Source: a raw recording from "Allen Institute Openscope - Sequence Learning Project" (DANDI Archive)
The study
Head-fixed mice on a running wheel passively watch three 2 s greyscale natural movie clips (A, B, C) while two-photon microscopy images four visual cortical areas at two depths each. Random-order sessions come before and after training sessions, in which A-B-C repeats for 50 minutes, followed by 20 minutes of random order.

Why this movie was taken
It is one of many recordings, not chosen for what it shows, and may be uneventful. Awake male mouse 695164 (142 days, Cux2-CreERT2;Camk2a-tTA;Ai93 GCaMP6f), with one earlier training session on record; primary visual cortex, 179 µm deep, repeats 33-43 of 500, 3 min into the session. GCaMP6f in upper-layer excitatory neurons brightens when a cell fires. Left: fluorescence, fixed contrast. Right: same field as dF/F against each pixel's median in this clip, 0% (black) to +35% (white); flickering speckle is noise. 142 frames, 0 to 59.32 s, about 0.42 s apart, each averaging 4 raw frames, so fast timing is blurred; smoothed, motion-corrected by the authors. Pixels 1.17 µm. Clips run back to back: A starts at -1.2, 4.8, 10.8 s and about every 6 s after; B follows A by 2 s, C by 4 s. Mean running speed is listed as 0 cm/s throughout.

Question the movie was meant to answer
Do visual cortical neurons respond to the clips, and does activity come to reflect prediction of a repeated sequence?

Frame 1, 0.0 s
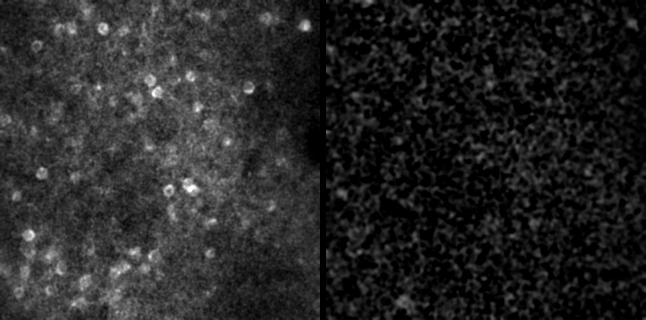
These are layer 2/3 excitatory neurons of primary visual cortex in an awake, stationary mouse. They receive drive from layer 4 and from neighbouring pyramidal cells, are held in check by local inhibition, and get feedback from higher visual areas. When a cell fires, calcium enters through voltage-gated channels and GCaMP6f brightens within a fraction of a second, then fades over roughly a second. Many somata appear as rings because the indicator fills the cytoplasm and is largely kept out of the nucleus; the haze between them is neuropil, the dendrites and axons of many labelled cells. The dim area along one side is probably shaded by surface vessels.

In other work, these neurons fire sparsely, each preferring particular image features, so each clip should recruit a small, different subset. The repeating A-B-C order lets us ask whether those responses recur every 6 s and, across sessions, whether they come to carry expectation.

Clip A is 1.2 s in, yet the population is close to its baseline: dF/F is mostly speckle, with only a few faint soma-sized spots near the field's margins. The brightest somata barely register there, so their brightness probably reflects indicator level or resting calcium rather than firing now.

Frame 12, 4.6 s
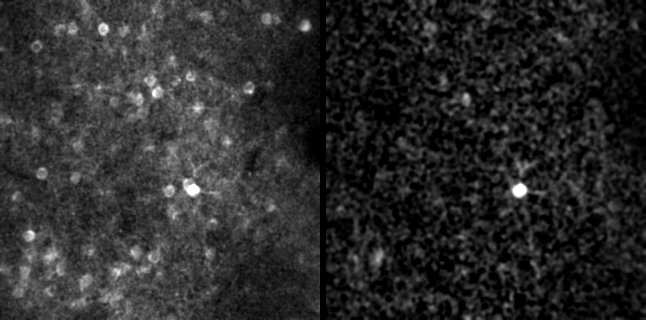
The population is firing sparsely and in turn, with one or a few cells active at a time. During clip B, a soma in the lower cluster brightens at 1.7 s and is back near baseline by 2.5 s, when two weaker cells are up elsewhere. At 2.9 s a strong transient appears in another cell, too soon after C begins to be a likely C response, so it was probably driven by late B or arose spontaneously. It is faint by 3.8 s as other cells brighten.

Now, late in C, one of a bright pair fires hard. Its soma saturates the dF/F scale and thin processes light up beside it, probably proximal dendrites filling with calcium as a burst of spikes propagates back into them. This cell's high resting brightness may therefore partly reflect frequent firing.

Local inhibition and narrow tuning probably keep the active set small. A single cycle cannot separate clip responses from spontaneous firing; locked cells should return about 6 s later.

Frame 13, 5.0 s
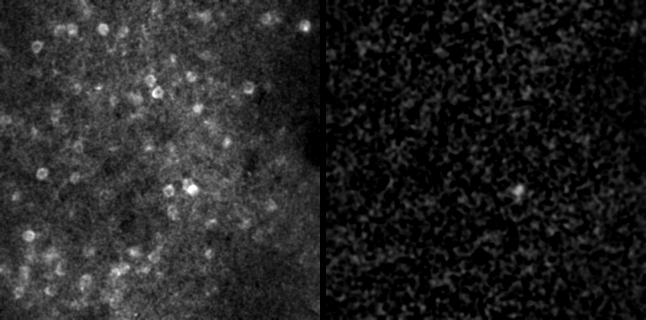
The strongly active cell has stopped or sharply slowed its firing, and calcium is being cleared from it. Its soma falls from saturating the dF/F scale to a modest residual within one 0.4 s step, and its lit processes drop back into the speckle. Pumps and exchangers in the membrane and endoplasmic reticulum probably remove the calcium, with GCaMP6f's unbinding adding some lag. Thin dendrites, with more membrane per volume, usually clear fastest, but their weaker signal would also reach the noise first. The true peak is hidden by the scale limit, so a decay time cannot be read here.

The weaker upper cell is also quiet, and the haze between somata looks slightly lower, perhaps because neuropil input dipped, though a small focus shift could do this too.

Clip A began only 0.2 s ago and no cell has clearly joined in. Cortical delay and indicator rise make this too early to call A ineffective.

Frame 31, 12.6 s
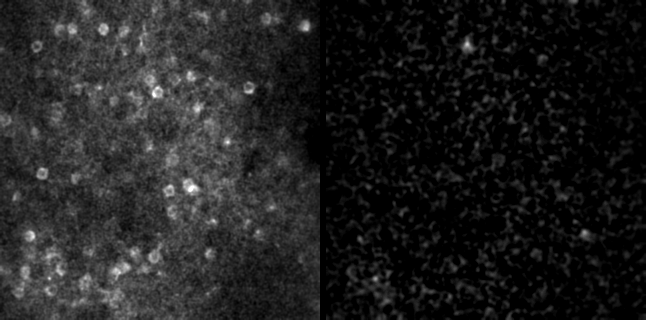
Firing stays sparse through a full A-B-C cycle, but one cell now repeats at nearly the same clip phase. The brighter member of the pair fires hard at 10.5 s, 1.7 s into C, with thin processes lit beside it, and stays bright at 10.9 s. It fired 1.8 s into the previous C, so it may prefer a late-C feature, though two cycles could still be chance.

Other neurons take turns. Late in A (6.3 s) the field is nearly silent. At 7.6 s, 0.8 s into B, a lower-cluster neuron saturates dF/F and is almost back to baseline one step later; it lies about 20 µm from the cell that fired at 1.7 s, so it is a different one. A small upper-field soma saturates at 8.0 and 8.4 s while a patch of fine spots lights at the lower margin, and a side-margin soma saturates at 9.7 s, 0.9 s into C. Two margin cells burst at 10.9 s, too early in A to be A responses.

Another soma fires 0.6 s into A, at 11.4 s, and is quiet by 12.6 s, when an elongated structure, probably a dendrite, is lit. A weaker lower cell is up at both 8.8 and 12.6 s, which a single preferred clip moment would not explain.

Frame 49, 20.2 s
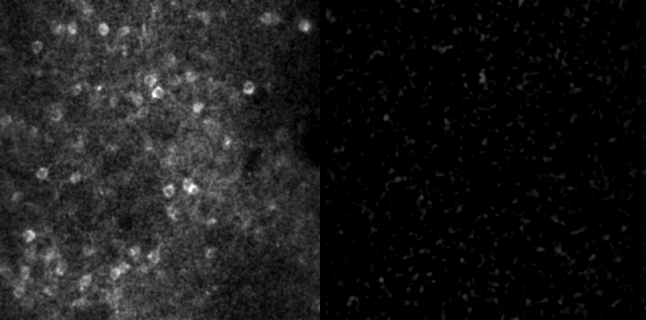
The population keeps firing sparsely, and two cells now look tied to the sequence. The brighter pair member fires at 16.4 and 16.8 s, its third late-C burst in three presentations, 1.6 to 1.8 s after onset. The lower-cluster neuron that saturated 0.8 s into B at 7.6 s saturates again at 13.5 s, 0.7 s into B, and is gone a step later, so it may follow an early-B feature. Three and two cycles are still few, and chance repeats remain possible.

An upper-central cell also saturates at 16.4 s, for the first time. Diffuse dF/F rises with it, as it did late in both earlier Cs, which fits neuropil input driven by the clip better than a random focus shift.

Other cells take turns: one rises at the very end of B and peaks at 15.1 s, so late B probably drove it. A ring-shaped soma fires at 17.7 s, 0.9 s into A, after a faint rise 1.0 s into the previous A. A strong cell and an elongated, probably dendritic, structure follow at 18.9 s, too soon after B onset to be likely B responses.

At 20.2 s, 1.4 s into B, the field is almost silent.

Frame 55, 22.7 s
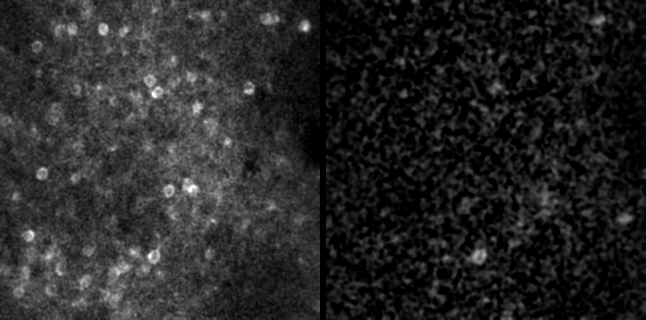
The bright pair is active in C again, but this time it is the other member that fires, so the pair is not one unit with one preference. At 21.9 s, 1.1 s into C, the partner, whose centre lies about 10 µm from the brighter cell's, saturates dF/F with faint short processes lit beside it. The brighter member, which burst 1.6 to 1.8 s into each of the three earlier Cs, shows no burst in this one. Its late-C firing therefore stands at three of four presentations, while the partner has fired strongly only once. The partner is near baseline by 22.3 s, suggesting a brief burst and fast calcium clearance. A weaker central soma is up with it, and the same soma rose 0.9 s into C at 9.7 s.

Before this, an upper-edge neuron that burst at 10.9 s fires strongly at 20.6 s, late in B, and fades into early C, so its residual signal there is not a C response.

Now, at the very end of C, a ring-shaped soma in the lower cluster and a cell near the opposite margin are modestly active. Diffuse dF/F is raised too, as it was late in the earlier Cs, which fits neuropil input recurring with the clip, although focus drift could contribute.

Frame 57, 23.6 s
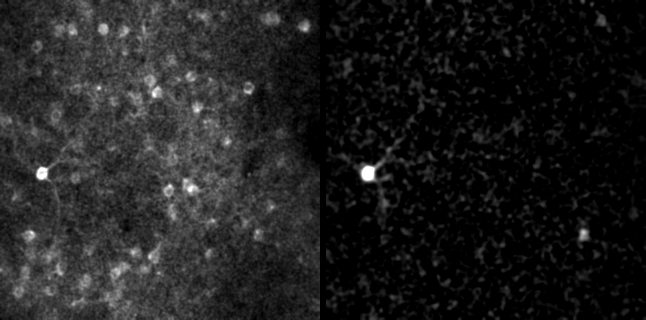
One neuron near the field's margin has just fired a strong burst, 0.7 s into clip A. Its soma was an ordinary dim ring at 22.7 s and still near baseline at 23.1 s, but now saturates dF/F, so the rise took no more than one or two time steps. Calcium has also risen in at least two dendrites, traceable for a few soma diameters, probably because back-propagating spikes open voltage-gated channels along them. This is the ring-shaped cell that fired 0.9 s into the previous A, at 17.7 s, and rose faintly 1.0 s into the A before that. Activity at nearly the same moment of three successive As makes it a good candidate for a clip-A response whose strength varies from one repeat to the next.

Before the burst, the population was almost silent: the lower-cluster ring cell faded within 0.4 s of its late-C activity.

A weaker soma across the field also appears; it was up faintly at 8.8 and 12.6 s, at other clip phases, so it may be firing sporadically. A small focus shift could sharpen such a weak signal, but hardly explains the large burst.

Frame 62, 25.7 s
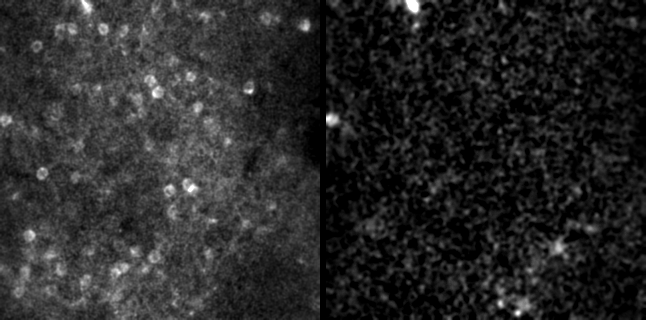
Activity passes from the strongly firing clip-A cell to a different set of neurons early in B. The A cell probably stopped after one burst: by 24.0 s its dendrites have dropped into the noise and its dF/F is a ring, showing calcium signal in the cytoplasm around an indicator-poor nucleus. By 24.4 s it is back near baseline. The population is then almost silent 1.6 s into A, much as it was late in an earlier A, which may reflect weak drive from those scenes or local inhibition.

A cell cut off by the upper edge brightens at 25.2 s, 0.4 s into B, and saturates dF/F by 25.7 s, with a faint spot in line with its tapered end, probably its dendrite. A side-margin soma joins it. So does the patch of fine spots at the lower margin that was lit in B at 8.0 s; with thin lines leading inward, these look more like dendrites of a neuron mostly outside the plane than separate somata. This timing fits a B response. Diffuse dF/F also rises, probably from shared neuropil input, though focus could contribute.

The weaker soma seen at 23.6 s vanishes, then returns at 24.8 s, too early for B; sporadic firing or focus shift could explain it.

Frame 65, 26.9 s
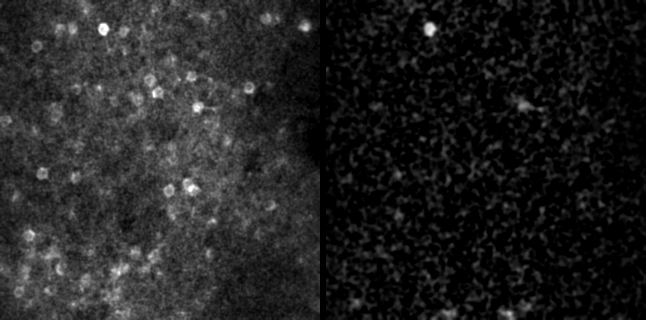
Late in B, the active set turns over almost completely, so these neurons probably follow different moments of the clip rather than B as a whole. The side-margin soma peaks at 26.1 s, 1.2 s into B, while another cell some 60 µm inward flashes on. That inward cell also fired at 18.9 s, just after B onset, so it is not tied to one moment of B. Both fade over the next two steps, as does the upper-edge cell, suggesting short bursts followed by calcium clearance. The branch-like patch at the lower margin stays lit from 25.7 to 26.5 s, in mid-B as at 8.0 s, which hints at a repeating B response.

A separate ring-shaped soma near the upper margin then fires at 26.5 s, 1.6 s into B, and still saturates much of its ring now. It is a different cell from the upper-edge one that burst at 20.6 s, but it rose weakly at that time too, at the same phase of B.

By 26.9 s another soma, which fired early in A at 11.4 s, has brightened with a short process, probably a dendrite. C has only just begun, so neither of these two is likely to be responding to it. Diffuse dF/F has fallen, perhaps with neuropil input or a focus shift.

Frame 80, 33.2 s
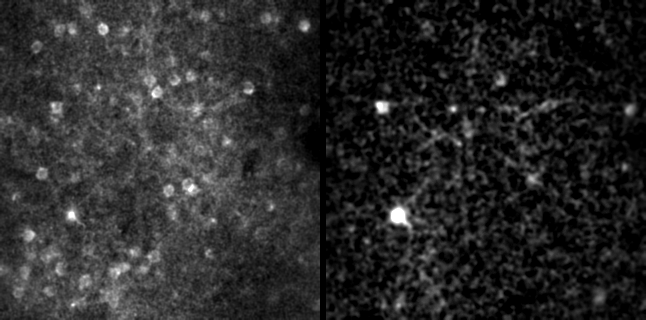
Single bursts near clip transitions give way to several neurons active together early in C. The upper-central cell that fired late in C at 16.4 s saturates again at 28.6 s, 1.7 s into C, so it may prefer a late-C feature. The cell with a process that was weakly active at 26.9 s saturates at 29.0 s, only 0.1 s into A, and so probably responded to late C or fired spontaneously. Late A is again sparse, with one spot too small for a soma at 30.3 s, perhaps a dendrite in cross-section, and a lower soma at 30.7 s. At 32.8 s, 1.9 s into B, the ring-shaped soma near the upper margin saturates with a process lit beside it. It was active late in the two previous Bs, which points to a late-B response.

Now, 0.3 s into C, a lower soma saturates dF/F, with one short process lit beside it and a fainter trail on the other side, probably dendrites loaded by back-propagating spikes. The cell that fired at 18.9 and 26.1 s is strong too, and separate thin processes are visible. The timing could fit early C or late B. Diffuse dF/F also rises, perhaps from shared input, though focus may contribute.

The brighter pair member rises only faintly, at 31.1 s in B, and did not burst in the last C.

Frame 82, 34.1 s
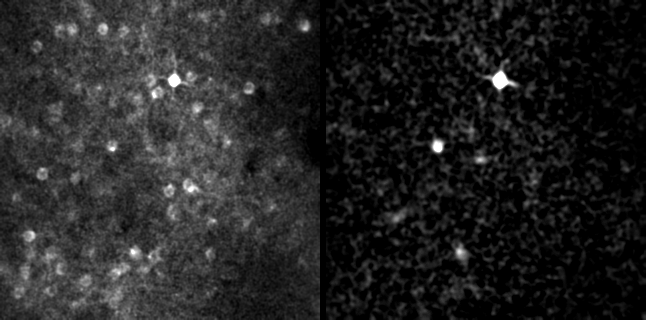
The population returns to brief bursts passed from cell to cell, and during the middle of C the active set is replaced almost completely. The lower neuron has probably stopped firing: its lit process is gone by 33.7 s, while its soma still holds calcium, and only a faint residue remains 1.2 s into C. At 33.7 s two other somata are bright. One is almost gone a step later. The other stays strong, which could mean continued firing or slower clearance; this central cell was also active 0.9 to 1.1 s into C at 9.7 and 21.9 s, so it may follow a mid-C feature in some repeats.

At 34.1 s the upper-central neuron, faintly raised at 33.2 s but near baseline at 33.7 s, fires the strongest burst of this interval. Short processes on either side of its soma light up, probably proximal dendrites invaded by back-propagating spikes. This is the cell that fired 1.6 and 1.7 s into C at 16.4 and 28.6 s. A third burst in the second half of C strengthens the case that it responds to this clip, although it stayed quiet in other Cs.

The bright pair shows no clear rise yet. Diffuse dF/F has fallen, perhaps with neuropil input or focus.

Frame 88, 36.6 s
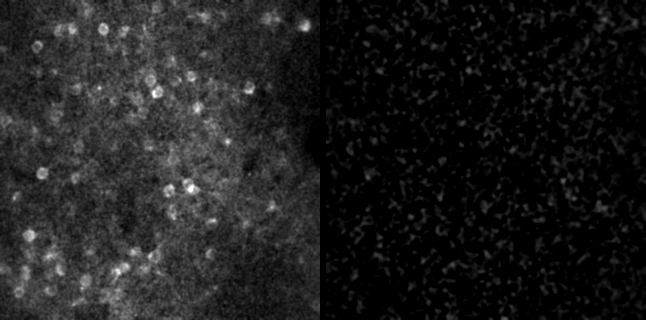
The population falls almost silent by late A, after a last run of separate bursts. The upper-central neuron's lit processes vanish by 34.5 s while its soma still saturates dF/F, and a clearly smaller signal remains at 34.9 s. Its burst thus spans 1.2 to 1.6 s into C before calcium declines. A spot just beneath it, rather small for a soma, then flashes for one step and could be a dendrite in cross-section.

Also at 34.9 s, a lower neuron fires hard, with faint dendrites radiating from it in several directions. A has only just begun, so late C or spontaneous firing is the likelier cause. An upper soma follows at 35.3 s, soon enough to fit early A, but it also rose about 1.2 s into B at 8.0, 26.1 and 32.0 s, so A is not its only effective input. At 35.8 s, 0.9 s into A, the ring-shaped margin cell that burst at 23.6 s rises weakly. It skipped the last A but was active at this phase in the three before, which fits an A response of variable strength.

The weaker partner in the bright pair also rises faintly at 35.8 s, after no clear response of either member to this C.

Near-silence has now recurred late in several As. Those scenes may drive these cells weakly; the lower diffuse dF/F also fits reduced neuropil input.

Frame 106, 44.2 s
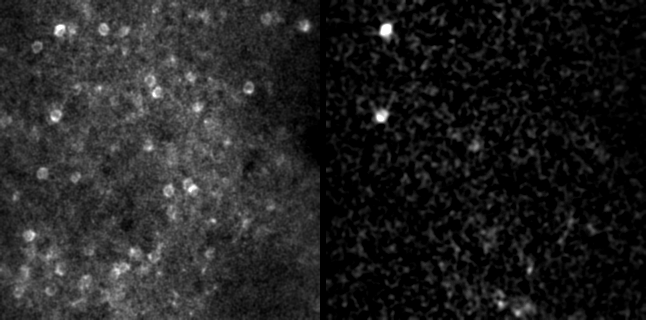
The population leaves its late-A silence and fires in sparse bursts through another cycle, and late C again recruits the same cells. The upper-central neuron fires at 40.4 s, 1.5 s into C, its fourth late-C burst in the last five presentations. At 40.8 s, 1.9 s into C, the brighter pair member fires strongly, as it did 1.6 to 1.8 s into the first three Cs. Its faint rises in B, the last at 37.9 s, show it is not strictly silent elsewhere, but all its strong bursts so far fall late in C. In between it skipped three Cs, so any response is unreliable, perhaps with fluctuating excitability.

By 41.7 s, 0.8 s into A, a different upper soma is strong and the ring-shaped margin cell rises weakly at its usual A phase. An edge neuron brightens at 42.9 s, at the switch to B and too early for B, so late A is not always silent.

Now, 1.3 s into B, two upper neurons saturate. Thin processes diverge from the lower one, probably dendrites loaded by back-propagating spikes. The branch-like lower-margin patch is lit too, as in mid-B at 8.0, 25.7 and 38.3 s, though not at 20.2 s when the field was almost silent.

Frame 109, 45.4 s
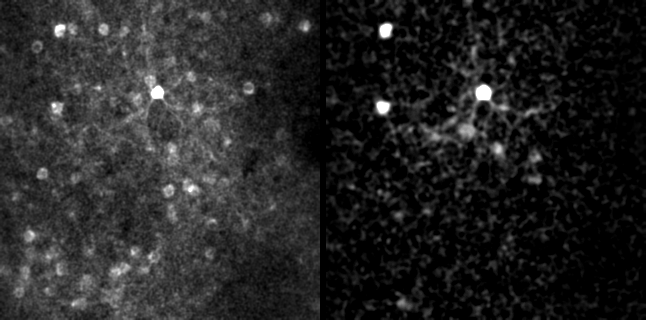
The population falls nearly silent across the B-to-C change, then several neurons fire together 0.5 s into C. Both strong late-B cells fade quickly: by 44.6 s the upper one holds only a residue and the lower is near baseline, so their bursts had probably ended. By 45.0 s almost nothing is active.

One step later a central neuron, previously an ordinary ring, fires a burst that saturates dF/F, with the most extensive lit dendrites so far. Several radiate from its soma, some traceable for several soma diameters, probably because back-propagating spikes opened calcium channels far along them. The upper cell fires again. The other saturating soma is a close neighbour of the late-B cell, about 12 µm away, rather than the same one. Weaker somata join below.

This timing fits a C response. Several cells were also active together early in C at 33.2 s, and that close neighbour was strong on both occasions, so the two groups overlap. It fired early and midway through B as well, however, and the central neuron was not part of the earlier group. Diffuse dF/F rises too, perhaps from shared input or a brief arousal change; a focus shift could add to it but hardly explains this burst.

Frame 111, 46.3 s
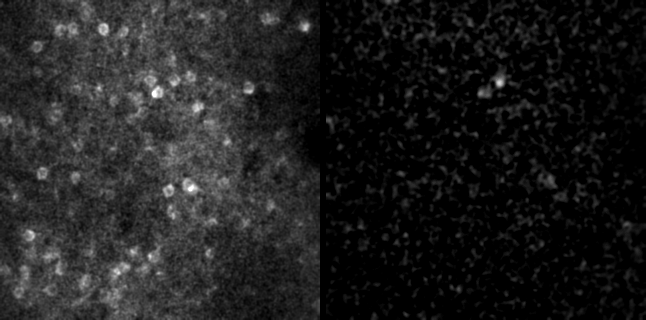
The group burst in early C ends quickly, but the participating cells recover at different rates. By 45.9 s, 1.0 s into C, the two other strongly active cells have dropped from saturating dF/F to baseline, while the central soma still saturates without its lit dendrites. Its larger calcium load may take longer to clear, or it may have fired a little longer; its thin dendrites again lose signal first. By 46.3 s only a modest somatic residue remains.

Diffuse dF/F falls along with the bursts, which fits a brief shared input or arousal fluctuation ending. A small focus shift could also contribute, especially to the two cells' very abrupt loss of signal.

Now, 1.4 s into C, a soma next to the central cell rises modestly. It is the upper-central neuron that has fired in the second half of C at 16.4, 28.6, 34.1 and 40.4 s, so this is probably its late-C response beginning again rather than refocusing or residue from its neighbour. The bright pair shows no clear rise, although its brighter member has usually fired slightly later in C than this.

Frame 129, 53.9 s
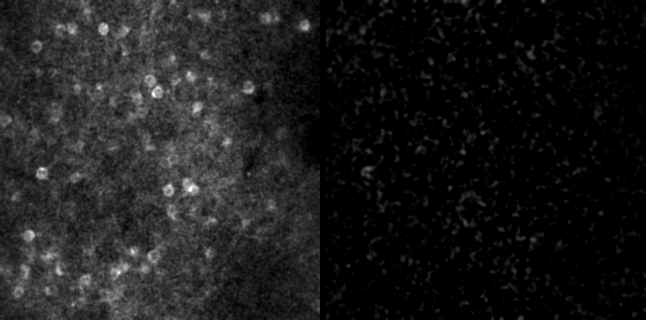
The upper-central neuron keeps returning late in C, now in six of the last seven presentations. Its rise peaks at 46.7 s, 1.8 s into C. In the next C it starts at 52.2 s and saturates dF/F at 52.6 s, 1.7 s in, with radiating processes lit, probably dendrites loaded by back-propagating spikes. Strength varies widely while the phase stays within 1.2 to 1.8 s, which fits an unreliable but clip-locked response.

Two adjacent neurons near the upper margin fire separately. One saturates at 48.4 s, 1.5 s into A, stays bright across B onset, and fires again at 50.5 s, so late A is not silent this time. The other fires at 46.7 and 52.6 s, both late in C. Neighbouring cells in mouse V1 often prefer different features.

Mid-B is nearly silent at 50.1 s, without the strong pair seen at 44.2 s, but by 50.5 s the lower-margin patch is lit again. At 50.9 s, as B gives way to C, the ring-shaped upper-margin soma saturates with a process beside it, close to its late-B phase in earlier cycles. It rises again late in C at 52.2 s.

By 53.9 s, 1.0 s into A, the field is quiet and the margin cell that often fires here shows no clear response.

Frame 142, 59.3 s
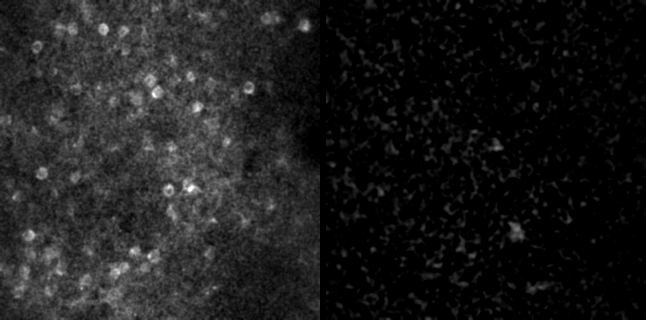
Sparse firing continues to the end, and late C recruits the same cells once more. An edge neuron saturates at 55.1 s, 0.2 s into B, near the A-to-B switch as at 42.9 s, so early B is not wholly quiet. At 56.4 s, 1.5 s into B, the lower-margin patch lights for the sixth B of ten in the same spatial pattern, with thin lines leading inward; this is more likely one neuron's dendrites than a group of cells.

By 57.6 s, 0.7 s into C, an upper-margin structure saturates dF/F with a short process lit. At 58.5 s, 1.6 s into C, the ring-shaped upper-margin neuron fires so strongly that its ring fills in, and the smaller cell beside it in time is the upper-central neuron, modestly active again. That makes seven of ten Cs in which it fired 1.2 to 1.8 s after onset. At 58.9 s, just at the switch to A, another central soma saturates, too early for A and so probably driven by late C or spontaneous. It is nearly gone by 59.3 s, leaving one modest lower soma.

No cell follows its clip on every repeat, but the repeated timing favours clip responses of variable strength over purely spontaneous firing. Whether prediction adds to them needs comparison with random order.

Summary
These layer 2/3 excitatory neurons combine visual drive, input from neighbouring pyramidal cells and feedback, and local inhibition probably keeps few of them active at once. Over ten A-B-C cycles they fired sparsely, in bursts that mostly faded within about a second as calcium was cleared. Quiet frames need not mean no spikes: in comparable population imaging most one- and two-spike events go undetected (PMC8060029).

No soma was clearly active at 0.0 s. The brighter cell of a pair burst late in C at 4.6, 10.5, 16.4 and 40.8 s; its partner fired at 21.9 s. From 16.4 s an upper-central cell fired 1.2–1.8 s into C in seven of eight cycles, most strongly at 34.1 and 52.6 s. A margin neuron was active 0.7–1.0 s into A in five cycles, with lit dendrites at 23.6 s. An upper-margin cell fired around the end of B (26.5, 32.8, 50.9 s) and also late in the last two Cs. Several neurons fired together early in C at 33.2 and 45.4 s, the second time with calcium spread along the dendrites. Near-silences separated these events, including 6.3, 20.2 and 36.6 s. By 59.3 s only weak signals remained.

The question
The first part is answered yes for a few cells. The upper-central cell in C, the margin cell in A and the brighter pair member in late C repeat at their phases more than chance when cycle timing is shuffled (p < 0.001 each), though each skips cycles. The margin cell is the weaker case, because it fired long bouts at other times in earlier recordings. In other work, V1 neurons answer natural movies in sparse, well-timed episodes of changing gain (PMC8397750). Other bursts here kept no fixed phase and may be spontaneous.

Prediction is not shown. In a random-order recording of the same field before training, the upper-central cell already fired about 1.4 s into three of six Cs, two of them after a grey screen. A central cell active 0.8–1.2 s into some Cs here fired 0.9–1.0 s into four of those six. Their C firing therefore needs neither training nor the preceding B. Whether training changes its size needs averages over all repeats.

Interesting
1. A patch at the lower margin lit in the same pattern midway through six of ten Bs (8.0, 25.7–26.5, 38.3, 44.2, 50.5, 56.4 s). Thin lines lead inward from it, so it is probably the dendrites of one neuron outside the plane or field rather than an ensemble of neighbours. Confidence is moderate; a volume stack and correlations over all 500 repeats would test it.

2. Dendrites lit up with the strongest somatic bursts (23.6, 45.4 s) and dropped out before the soma. I am fairly confident of the pattern, but back-propagating spikes are only the likely cause, and the weaker dendritic signal would reach noise first. Faster imaging of soma and dendrites, with voltage recording, could separate spike invasion from local dendritic events.

3. Diffuse dF/F followed the sequence, highest from late C into the first moments of A and lowest around the end of A (shuffle p about 0.001), with a similar curve in an earlier fixed-order recording of this field. That favours clip-driven neuropil input over random focus drift, although running speed was zero and clip-locked arousal, or small eye or brain movements, could contribute. Pupil tracking and a calcium-independent reference fluorophore would help.

